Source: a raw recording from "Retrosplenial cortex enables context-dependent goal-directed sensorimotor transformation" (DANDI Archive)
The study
Thirsty head-fixed mice learn to lick for water within 1 s of a brief single-whisker deflection, but only during one of two background noises; licking after a tone is always rewarded. The authors ask how context changes cortical activity flow from sensation to movement.

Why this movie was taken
It is one of many sessions in which a blue laser, aimed at one site per trial, excites inhibitory neurons to silence cortex locally. Awake mouse PB189 (VGAT-ChR2, inferred), jRGECO1a: brighter means more population calcium, but blood volume also alters brightness. One dF/F panel of left dorsal cortex through the skull; anterior right, lateral up, midline at bottom; top right is outside the brain. Any bright spot under the laser is light artefact. No single cells; no haemodynamic correction. Pixels 27.8 µm; 0.1 s per frame (5 raw frames averaged). Four 5 s trials are joined, so the picture jumps at 5, 10 and 15 s. Pink noise (whisker rewarded) throughout. Tone 1 s, no lick; whisker 6 s, lick ~6.4 s, water; whisker 11 s, lick ~11.3 s, water; no stimulus 16 s, no lick. Laser lasts 1 s from each of these times: at x 27%, y 89%; off-left control site; x 16%, y 31%; control site.

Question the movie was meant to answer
Where and when does cortical fluorescence change around stimuli, licks and laser, and does it differ between trials and laser sites?

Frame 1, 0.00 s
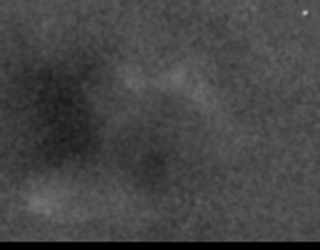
The left dorsal cortex of an awake, thirsty mouse is between stimuli, one second before the tone, and its activity is already patchy. Neurons carrying jRGECO1a brighten when calcium enters during spiking, so each patch averages thousands of cells and their processes; uncorrected blood volume adds slower changes. Whisker signals normally pass through brainstem and thalamus to barrel cortex, then to secondary somatosensory and whisker motor cortex. In trained mice, frontal and tongue-jaw motor areas help convert them into licking.

Here a broad posterior territory, probably visual cortex, lies below baseline, as does a smaller medial patch in mid-cortex. The posteromedial cortex by the midline, probably retrosplenial, is mildly raised, and so is a weak band through lateral, probably somatosensory, cortex. Such smooth, area-sized differences fit spontaneous network fluctuations or shifts in arousal and movement, though haemodynamics could contribute. Anterior cortex is near baseline, so nothing marks lick preparation.

The first trial pairs a tone with light near the posterior midline, probably over retrosplenial cortex. ChR2-driven inhibitory neurons should suppress local excitatory cells there, testing whether that area's output shapes activity elsewhere. Because ongoing activity is uneven, later responses must be judged against this pattern.

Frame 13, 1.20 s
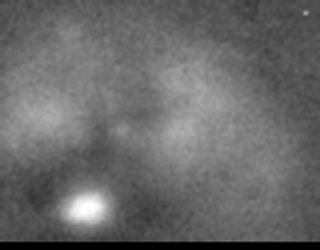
The dorsal cortex switches from local, fast-changing spontaneous activity to a broad response just after the tone and laser begin. Before the tone, the posterior, probably visual, territory dims further and largely recovers, then a strip along its anteromedial edge brightens briefly. Turnover within a few tenths of a second suggests mostly neuronal activity rather than slow blood-volume change.

At tone onset a small posterolateral patch brightens, possibly auditory cortex. By 1.2 s calcium is raised in posterior cortex and from central, probably somatosensory, into frontal cortex, too early for a typical blood-volume rise. Sound-triggered arousal or body movement could recruit this much cortex, and the mouse might also see the laser. The mouse does not lick, so this activity alone is not a lick command.

The intense medial spot is laser artefact and hides the targeted cells. Nearby midline cortex stays dim, compatible with inhibition, but parts were already dim beforehand, so suppression is unproven.

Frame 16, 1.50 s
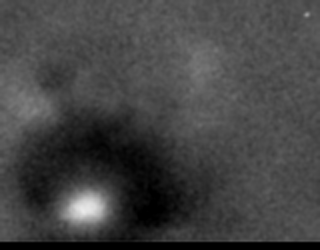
Inhibition now appears to take hold around the laser site while the broad tone-time response dies away. From 1.2 to 1.5 s a dark crescent deepens and widens around the targeted, probably retrosplenial, cortex, reaching parietal and medial visual territory and extending anteriorly along the midline. This strengthens the earlier, unproven case for suppression. ChR2-driven inhibitory cells probably silence nearby excitatory neurons, and the loss of their recurrent drive could carry the effect beyond the light. The gradual deepening fits calcium clearing and jRGECO1a releasing it more slowly than spiking stops. The laser spot also dims, perhaps because calcium falls beneath the constant artefact. Rising blood volume could add darkening, especially toward 1.5 s.

Somatosensory and frontal cortex return almost to baseline, leaving a faint lateral patch, so the response was transient. Far posterior cortex stays mildly raised beside a new small dark patch, so the decline is uneven. Loss of retrosplenial output might hasten the distant decay, but a brief tone response would fade anyway.

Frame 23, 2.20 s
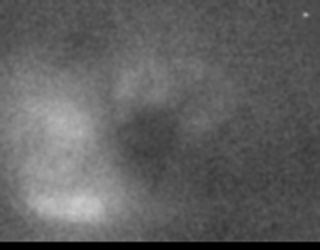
Posterior cortex escapes inhibition and overshoots baseline when the laser ends. Until 2.0 s the suppression evolves: it spreads posterolaterally into probable visual cortex by 1.8 s, then its deepest part lies anterolateral to the laser, probably in parietal and medial somatosensory cortex, while lateral visual territory begins recovering. Inhibition thus reshapes a network that stays active, rather than imposing a fixed hole.

Within 0.2 s of the nominal laser end, retrosplenial and visual cortex swing above baseline, too fast for blood volume alone. This is probably rebound: excitatory cells resume firing with rested synapses and renewed recurrent or thalamic drive, though visible light offset or movement could contribute. The brightness now stretches along the midline beyond the spot, so it is mostly tissue signal; residual light or blue-light photoactivation of jRGECO1a may add locally.

The parietal–somatosensory patch recovers more slowly, with weak activity on its lateral and anterior edges. Frontal cortex stays near baseline, consistent with no lick.

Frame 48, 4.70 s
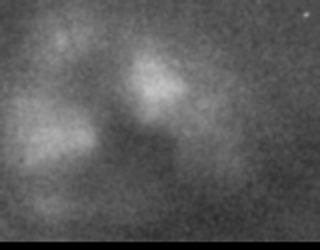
Posterior cortex leaves its post-laser rebound and returns to fluctuating, area-by-area activity. The overshoot moves from the midline into probable visual cortex, which peaks around 2.4–2.6 s with lateral somatosensory cortex co-active, while the retrosplenial signal is already falling. By 3.0 s visual and parietal cortex have dropped to or below baseline as a separate patch, perhaps limb somatosensory cortex, brightens. This undershoot could reflect synaptic fatigue or recruited inhibition after synchronous firing, or simply the next spontaneous fluctuation.

Lateral visual cortex is raised again by 3.1 s and stays active to the end, while areas in front of it come and go. Probable barrel cortex is active at 3.2–3.4 s and again at 3.8 s, but falls close to baseline by 4.0 s, when retrosplenial cortex dips briefly. By 4.7 s a compact patch dominates lateral somatosensory cortex. It lies about 1 mm anterior to the expected site of the main whisker columns, so it is probably snout, lip or small-whisker territory. With no whisker stimulus, self-generated facial movement could drive it, but behaviour is not visible here. Reversals within 0.4 s favour neuronal activity, although a vessel-like line near retrosplenial cortex at 3.0–3.4 s hints at blood or motion effects. Medial frontal cortex stays low, offering no sign of a lick command.

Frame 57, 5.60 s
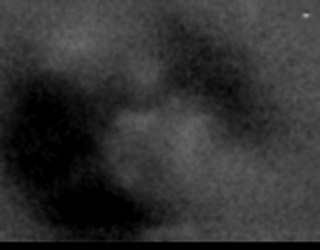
The cortex now belongs to a new trial: the recording jumps at 5.0 s, so the broad activation of posterior, somatosensory and medial cortex at 4.8 s does not lead into what follows. No laser or whisker stimulus has arrived, so these changes are ongoing activity.

At 5.2 s visual cortex is active while probable barrel and neighbouring medial sensorimotor cortex dip below baseline. The dip shrinks to the barrel region by 5.3 s and weakens at 5.4 s. At 5.5 s an oblique dip crosses orofacial and lateral frontal cortex. It is weaker by 5.6 s, when visual and retrosplenial cortex fall deeply within 0.1 s while central somatosensory cortex has recovered. Reversals this fast favour brief network pauses, probably the synchronized fluctuations of quiet wakefulness, though movement or blood volume could contribute. In other awake mice, visual cortex shows a 3–6 Hz rhythm with non-spiking gaps of 50–150 ms [PMC6367010].

These unstimulated dips look as dark as the earlier laser-time suppression, but both reach the bottom of the display range, so depth cannot separate them. Duration does: retrosplenial cortex stayed dim for about 0.7 s under the laser, whereas its unlit dips so far have been momentary. The whisker stimulus 0.4 s from now will meet an uneven cortex.

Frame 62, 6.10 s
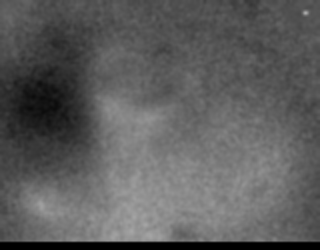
Whisker input now appears to reach the cortex. At 6.0 s a compact patch lights up just anterior to the dim visual territory, probably the deflected whisker's column in barrel cortex, driven through thalamus. It is absent at 5.9 s and appears on schedule, so it is probably evoked, and it offers a functional landmark for barrel cortex. By 6.1 s it has merged into a wider arc, while calcium rises across medial sensorimotor, frontal and posteromedial, probably retrosplenial, cortex. Barrel output to whisker motor cortex could contribute, but so could arousal, whisking or early lick preparation; the lick is still about 0.3 s away, and the unlicked tone also recruited broad cortex.

Beforehand, central sensorimotor cortex brightens spontaneously at 5.7 s and fades, and visual cortex, after partial recovery, dips again at 5.9 s. That dip persists laterally at 6.1 s, so ongoing fluctuations overlap the response. The laser is off the brain in this trial, so none of this reflects cortical inhibition.

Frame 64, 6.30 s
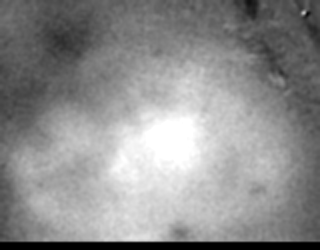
The cortex escalates from a whisker response into near-global activation just before the lick at about 6.4 s. At 6.2 s calcium rises across somatosensory, frontal and midline cortex, with two foci anteromedial and medial to the earlier barrel-region patch. By 6.3 s they enlarge and join, the anterior one strongest, probably in limb somatosensory and adjoining motor cortex. Medial visual cortex brightens too, while a posterolateral patch stays low.

The strongest activity is therefore no longer in the whisker column. Barrel output may have helped trigger it, but paired light and dark edges outside the brain from 6.2 s suggest the mouse is already moving. Limb and trunk feedback, motor commands and arousal could all contribute; lick preparation may be part of the raised frontal signal but cannot be separated here. The response exceeds the unlicked tone response, consistent with action engaging more cortex. Its speed favours neuronal calcium over blood volume, and smooth, area-sized growth argues against motion artefact alone.

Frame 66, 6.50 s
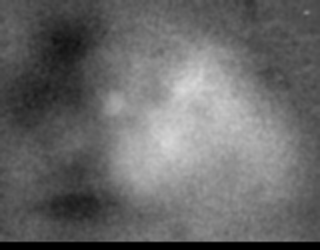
The cortex passes from near-global activation to a more selective anterior state as the lick begins. The strong focus in probable limb sensorimotor cortex shrinks by 6.4 s and is modest by 6.5 s. Visual cortex holds up until 6.4 s, then it and retrosplenial cortex fall abruptly, parts going below baseline. Lateral sensorimotor and frontal cortex stay raised, with a distinct anterolateral focus. That focus may lie in orofacial or tongue-jaw cortex, where tongue feedback and licking commands would converge, but a single trial cannot separate the two.

A small round patch also emerges by 6.4 s, near where the whisker response began, perhaps barrel cortex still active from the stimulus or from whisking.

The posterior drop probably reflects synchronized withdrawal of excitation or recruited inhibition. It is too fast for blood volume alone, although fading edges outside the brain suggest that settling motion contributes. The retrosplenial dip lies close to the first trial's laser site, yet no laser reaches it now. It is shallower than the laser-time dimming and has only just appeared, so it shows that posterior cortex can dip unaided without explaining the roughly 0.7 s suppression in the first trial.

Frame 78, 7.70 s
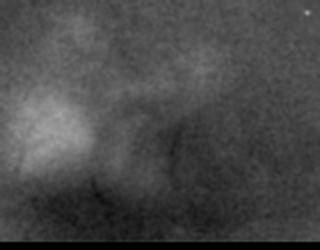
Visual cortex swings between silence and activity while sensorimotor cortex stays driven and the mouse is probably drinking; then the cortex leaves that state. Visual cortex is low at 6.6 s, activity spreads back through it and retrosplenial cortex at 6.7 s, with edge shifts outside the brain suggesting movement, and by 6.9 s visual cortex has plunged far below baseline. The adjoining posterior retrosplenial cortex dips only slightly, and retrosplenial cortex farther forward stays raised. Such swings resemble the 3–6 Hz alternation of firing and brief pauses known in awake mouse visual cortex [PMC6367010], though too few cycles are seen here to call it a rhythm. Meanwhile the anterolateral focus becomes compact and strongest. A focus that outlasts lick onset fits tongue and jaw feedback in orofacial cortex, with continued licking commands possible. The plunge is less extensive than the silences before the whisker stimulus, and because the off-brain laser stays on throughout, local inhibition does not easily explain its reversals.

By 7.1 s the contrast collapses, leaving weak lateral activity. A medial, probably parietal or trunk, patch peaks at 7.2–7.3 s, then visual cortex rises through 7.7 s as retrosplenial and medial frontal cortex dim. This resembles a return to spontaneous, area-by-area activity. Thin, vessel-like dark lines at 7.5–7.7 s suggest that delayed blood-volume increase, or motion, contributes to the medial dimming.

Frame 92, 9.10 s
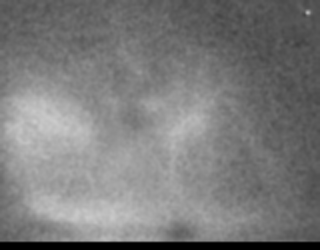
Retrosplenial and visual cortex pass through two separate brief silences and then recover together, with no laser and no scheduled stimulus. At 7.9 s the dip centres on retrosplenial cortex while visual cortex is still near or above baseline. By 8.1 s retrosplenial cortex is back at baseline and medial visual cortex is raised. A new dip then takes in visual and posterior retrosplenial cortex at 8.2 s, with a prong toward the barrel region, while lateral frontal areas stay weakly raised. By 8.4 s visual and retrosplenial cortex are well above baseline. This fits brief coordinated pauses and returns of excitation across connected posterior areas, probably spontaneous, although ongoing drinking or movement could pace them. In other awake mice, 5-Hz bouts in visual cortex are accompanied by similar ones in retrosplenial cortex [PMC12894671]. Because the second swing takes about 0.2 s without light, a fast overshoot alone does not prove rebound from inhibition after the first laser.

Activity then moves between areas: a patch near the barrel region at 8.6 s, lateral visual cortex peaking at 8.9–9.0 s, and by 9.1 s retrosplenial and probable limb sensorimotor cortex active together. The formerly dark, vessel-like line is now faintly bright, so falling blood volume or motion may contribute to the slower, widespread brightening.

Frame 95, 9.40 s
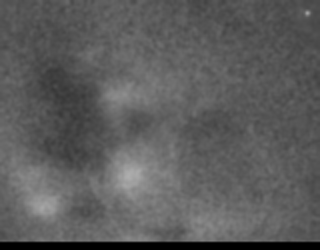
Posterior cortex breaks up its shared active state, with retrosplenial activity falling before visual activity. The retrosplenial band shrinks sharply by 9.2 s, leaving a relatively quiet strip at its border with medial visual cortex, while visual cortex stays active. Visual activity then weakens and shifts posteromedially at 9.3 s. By 9.4 s most of visual cortex has dropped to about baseline, and a small focus remains near the posterior midline. Retrosplenial cortex also dipped first at 7.9 s, but there visual cortex rose again before its own dip. These two cases therefore do not show a pause passing from one area to the other; a shared thalamic or arousal drive could time both.

Meanwhile a compact medial patch, probably parietal or trunk somatosensory cortex, switches on at 9.3 s and persists, joined at 9.4 s by one near the barrel region as limb sensorimotor cortex fades. Self-generated movement could drive these patches, but no stimulus or laser does. Opposite changes in neighbouring areas argue against blood volume or motion alone, although the last visual drop is abrupt for jRGECO1a decay.

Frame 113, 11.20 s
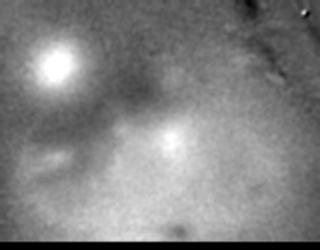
Whisker stimulation is followed by broad activation of medial, sensorimotor and frontal cortex, while cortex beside the laser stays out of it. The laser now lies over posterolateral, probably lateral visual, cortex. By 11.2 s calcium is raised widely, strongest in probable limb sensorimotor cortex, as before the earlier rewarded lick. Shifted edges outside the brain suggest that movement has begun just before the lick at about 11.3 s, so feedback, motor commands and arousal could all contribute.

A dim band near baseline separates this activity from the laser, crossing visual cortex toward the barrel region. ChR2-driven inhibition could create it, probably beyond the lit cells: in other mice such silencing spreads a millimetre or more [PMC6892606]. But lateral somatosensory cortex was already in a moderate, unstimulated dip at 10.9 s, so part may be carry-over. A small patch stands at the whisker site at 11.0 s, yet it was already there at 10.9 s and has faded by 11.1 s, so it cannot be called a whisker response. The whisker site does not climb as it did in the off-brain trial; inhibition reaching it is one explanation, its different starting state another.

Before this, lateral somatosensory cortex flared at 9.7–9.9 s; after the jump, visual cortex switched from quiet to active by 10.3 s and retrosplenial cortex dipped at 10.6 s.

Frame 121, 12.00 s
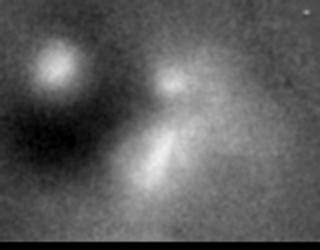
Lateral visual cortex now appears held down beside the laser while sensorimotor cortex stays active through the rewarded lick. Limb sensorimotor activity is strong at lick onset, about 11.3 s, and medial visual cortex is still active. By 11.5 s visual cortex falls. Its medial part recovers at 11.6 s, dips again by 11.8 s and begins to return at 12.0 s, yet the core near the laser stays dark throughout, deepest at 12.0 s. The whisker site is also at or below baseline for most of this time, whereas it stayed raised through the off-brain lick. There, activity swept back through most of visual cortex at 6.7 s, so this persistence favours ChR2-driven inhibition superimposed on fluctuations shared with that trial. One trial cannot prove it, and blood volume may deepen the later darkening.

A round anterolateral focus appears by 11.5 s and peaks around 11.7 s, at the same place as the focus during the first rewarded lick, so it probably marks orofacial cortex engaged by tongue and jaw movement. An elongated medial patch, probably parietal–limb or trunk cortex, peaks at 11.7–11.8 s, then weakens. Body feedback and drinking could drive it; edge shifts outside the brain also subside by 12.0 s, suggesting calmer movement. Because the mouse licked, light here did not block sensation-to-action conversion on this trial.

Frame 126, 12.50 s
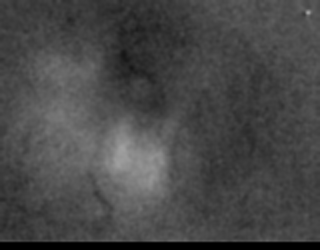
Lateral visual cortex is released from its silence as the laser ends, while the rest of cortex leaves the lick-related state. The darkest region beside the light is nearly back to baseline by 12.1 s and mildly raised by 12.2 s, which fits excitatory cells resuming firing once ChR2 drive stops. The lit site keeps a weak, irregular glow reaching anteriorly, probably mostly tissue activity, with possible blue-light photoactivation of jRGECO1a.

The off-brain trial tempers this reading: its posterior dip also lifted around laser end, and the same medial parietal or trunk patch peaked at 7.2–7.3 s. Here that patch has weakened from its lick-time maximum by 12.0 s, then brightens again in compact form at 12.2–12.3 s and fades by 12.5 s, so reward-related movement or body feedback, or visible light offset, could time both sequences.

The anterolateral, probably orofacial, focus is weak by 12.1 s, as expected if licking has slowed, and lateral somatosensory and frontal cortex then sink below baseline. Sharpening dark, vessel-like lines, about 1.2 s after the lick, suggest that rising blood volume or motion adds to this slower dimming.

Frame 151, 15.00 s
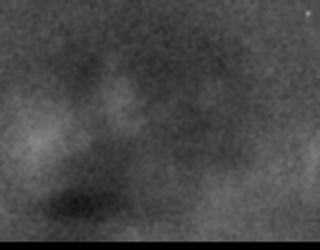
Visual cortex surges strongly, then flickers through a momentary deep silence and recovers, with no laser or scheduled stimulus. As the parietal or trunk patch fades at 12.9 s, activity gathers in visual cortex and peaks laterally around 13.5 s, while retrosplenial cortex drops out for about 0.1 s at 13.4 s and parietal to lateral sensorimotor cortex dips at 13.6 s. That is about 1.5 s after laser end, late for direct rebound, and visual cortex was also active at about this stage of the off-brain trial.

Visual activity shrinks by 13.8 s as midline cortex brightens. By 14.2 s a trough links lateral visual and somatosensory cortex. At 14.6 s visual and posterior retrosplenial cortex plunge while lateral sensorimotor cortex stays mildly raised, and by 14.7 s posterior cortex is active again. Shared withdrawal and return of excitation probably drive this spontaneous pause. Such a deep unlit dip means that depth alone cannot prove the earlier ChR2 suppression; the suppression's persistence, against a pause of about 0.1 s here, remains the better evidence. Vessel lines turn from dark to bright, so falling blood volume or motion probably adds to the medial brightening.

At 15.0 s the fourth trial begins, so its moderate visual activity and retrosplenial dip are a new starting state, not recovery.

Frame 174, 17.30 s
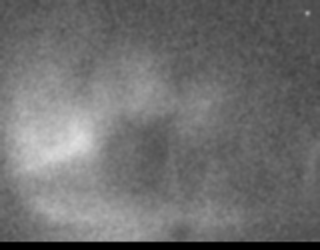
Posterior cortex goes through repeated silences and rebounds with no stimulus, no lick and the laser off the brain. Before the laser, activity builds along an arc from anterolateral visual through lateral somatosensory cortex, peaking around 15.8 s. By 16.2 s lateral visual and parietal–retrosplenial cortex have dropped. Medial visual and retrosplenial cortex rebound at 16.4 s, silence covers nearly all posterior cortex at 16.5 s, and after partial recovery visual cortex falls again, deepest at 16.8 s. Medial areas recover by 16.9 s while lateral visual cortex stays dark, then visual cortex surges at 17.3 s.

Withdrawn excitation, then synchronized resumption, probably drives this without local ChR2 inhibition, although seeing the laser or moving could time it. Bright vessel-like lines at 16.5 s hint at blood-volume change or motion, but the reversals are too fast and large for blood alone. Lateral visual cortex stays low for about 0.5 s here, which weakens persistence as evidence for its ChR2 suppression in the third trial. The first trial is different: retrosplenial cortex dips only momentarily here, not for about 0.7 s as it did under the light. The near-global activation before both rewarded licks is absent, linking it more closely to stimulus and action.

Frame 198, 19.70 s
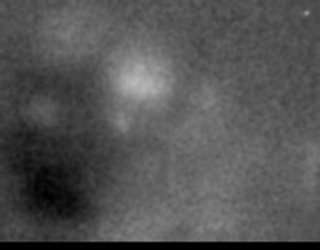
Spontaneous activity keeps rotating among visual, retrosplenial and somatosensory cortex, then ends in another posterior silence, 2.7 s after the laser went off. Visual cortex peaks around 17.7 s while parietal cortex stays low, and a small patch at the whisker site is active at 17.6 s. By 18.1 s activity extends along a somatosensory arc with a focus at its anterior end, probably orofacial cortex, and by 18.5 s this arc has faded, leaving visual and retrosplenial signals. At 18.6 s retrosplenial, parietal, limb and whisker cortex rise together for about 0.2 s, around a sharp focus at the medial edge of the barrel region. With no stimulus or lick, a small movement or arousal change could trigger this, but edges outside the brain do not shift.

Posterior retrosplenial cortex drops by 18.9 s, yet visual cortex surges again at 19.3 s before medial visual and adjoining posterior retrosplenial cortex plunge by 19.7 s. The intervening surge shows that retrosplenial cortex does not simply drag visual cortex down; a shared thalamic or arousal drive may time the final collapse.

The somatosensory focus moves anterolaterally by 18.9 s, broadens and is strong at 19.7 s. Whisking or local recurrent excitation could sustain it without a whisker stimulus. Its opposite sign to the posterior plunge argues against a global blood-volume change. The 18.6 s rise is much weaker than the near-global activation before the two rewarded licks.

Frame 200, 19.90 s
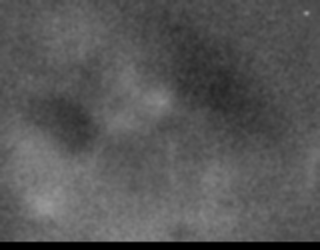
Visual cortex comes out of its silence within 0.1 s, and activity then moves through it while lateral sensorimotor and frontal cortex go quiet. At 19.8 s a lateral visual patch and posterior retrosplenial cortex are raised. By 19.9 s the lateral patch has faded and a dip has appeared on its anteromedial flank, while a compact medial visual focus brightens where the silence had been deepest. Excitation probably resumes at slightly different times across connected visual areas, perhaps paced by shared thalamic input. The drops are abrupt for jRGECO1a decay, so motion may contribute, but opposite changes in neighbouring areas argue against blood volume alone.

The barrel-region patch weakens and shrinks to a small focus at its anteromedial edge, as if its local drive has ended. The new lateral sensorimotor–frontal dip lies roughly where activity persisted during the first rewarded lick.

With no stimulus, lick or laser, the trial ends still fluctuating. Reorganization this fast means that a dip or surge lasting 0.1–0.2 s cannot be credited to a laser from one trial; repeated, aligned trials are needed.

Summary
Dorsal cortex carries spontaneous activity that stimuli, movement and silencing act upon. jRGECO1a brightness mainly reports pooled neuronal calcium, with slower blood-volume changes. Visual, retrosplenial and somatosensory areas rise and fall within tenths of a second, including deep unstimulated posterior silences (5.6, 5.9, 8.2, 14.6, 16.5–16.8, 19.7 s), most lasting only 0.1–0.2 s. "Silence" here means dim against each site's own low-activity baseline, and the deepest dips reach the bottom of the display range.

The unlicked tone with posteromedial laser was followed by brief, broad activation (1.1–1.3 s), sustained dimming around the light (1.4–2.0 s) and overshoot (2.2 s). Whisker deflection with off-brain laser lit a probable barrel-cortex patch at 6.0 s. Activity became near-global by 6.3 s, then more anterolateral through licking (6.5–6.9 s). The second whisker trial again activated sensorimotor cortex (11.2–11.3 s) and the same orofacial focus (11.7 s), while lateral visual cortex near the laser stayed dark until about 12.0 s and no clear whisker response appeared. With no stimulus or lick, activity built at 15.8 s, fell silent at 16.5–16.8 s and surged at 17.3 s. A brief broad rise came at 18.6 s, and visual cortex was again reorganizing at 19.9 s.

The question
Partly. The movie shows where and when fluorescence changes. Whisker-evoked signal appears in probable barrel cortex at 6.0 s, and widespread, sensorimotor-dominated activation precedes both licks (6.2–6.3, 11.2 s), exceeding the tone response (1.2 s) and absent without a stimulus. This sequence fits sensation leading to action, but movement, arousal and motor commands overlap.

Inhibition is the likely cause of the retrosplenial dimming: it lasted about 0.7 s under the light, whereas unlit dips at the same site lasted about 0.1 s in this clip and at most 0.3 s in four other calcium clips. A second mouse lit at a posterior site shows the same sustained dip and overshoot, as expected for ChR2 silencing, which spreads beyond the light and ends in rebound [PMC6892606]. Suppression of lateral visual cortex (11.4–12.0 s) is less certain, because it also stayed low for about 0.5 s without light (16.5–17.0 s). Laser site varies with stimulus and outcome, and only the whisker-rewarded context appears, so differences between sites or contexts cannot be isolated.

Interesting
1. A medial parietal or trunk patch peaks about 0.8–0.9 s after both rewarded licks (7.2–7.3, 12.2–12.3 s), the second time after an earlier, larger peak at 11.7–11.8 s. In another session of this mouse the same region peaks 0.6–0.9 s after three rewarded licks, always 0.1–0.3 s after laser end. It could reflect drinking posture, body feedback or visible light offset. Moderate confidence that it recurs, low for its cause; align many trials to lick, water and laser end separately, with body video.

2. An oblique dip through lateral sensorimotor–frontal cortex recurs at nearly the same place at 5.5–5.6 s, fading by 5.9 s, and at 19.9 s, without stimulus or lick. It could be a shared orofacial–frontal network state. The resemblance is fairly clear, its meaning uncertain; test recurrence across sessions against pupil, whisking and jaw movement, with haemodynamic correction.

3. Visual and retrosplenial cortex share fast pauses. Retrosplenial cortex sometimes falls first (7.9, 9.2, 18.9 s), but visual activity held up or rose again before its own dip at 8.2 and 19.7 s. In the off-brain laser trials the two areas correlate best with no delay at 0.1 s sampling. In other mice, 5-Hz bouts in visual cortex are followed by retrosplenial ones about 18 ms later [PMC12894671], too short a lag to see here. Common thalamic drive or fast mutual coupling could explain this; measure lags at the raw frame rate, record both areas electrically, and silence retrosplenial cortex at varied phases.

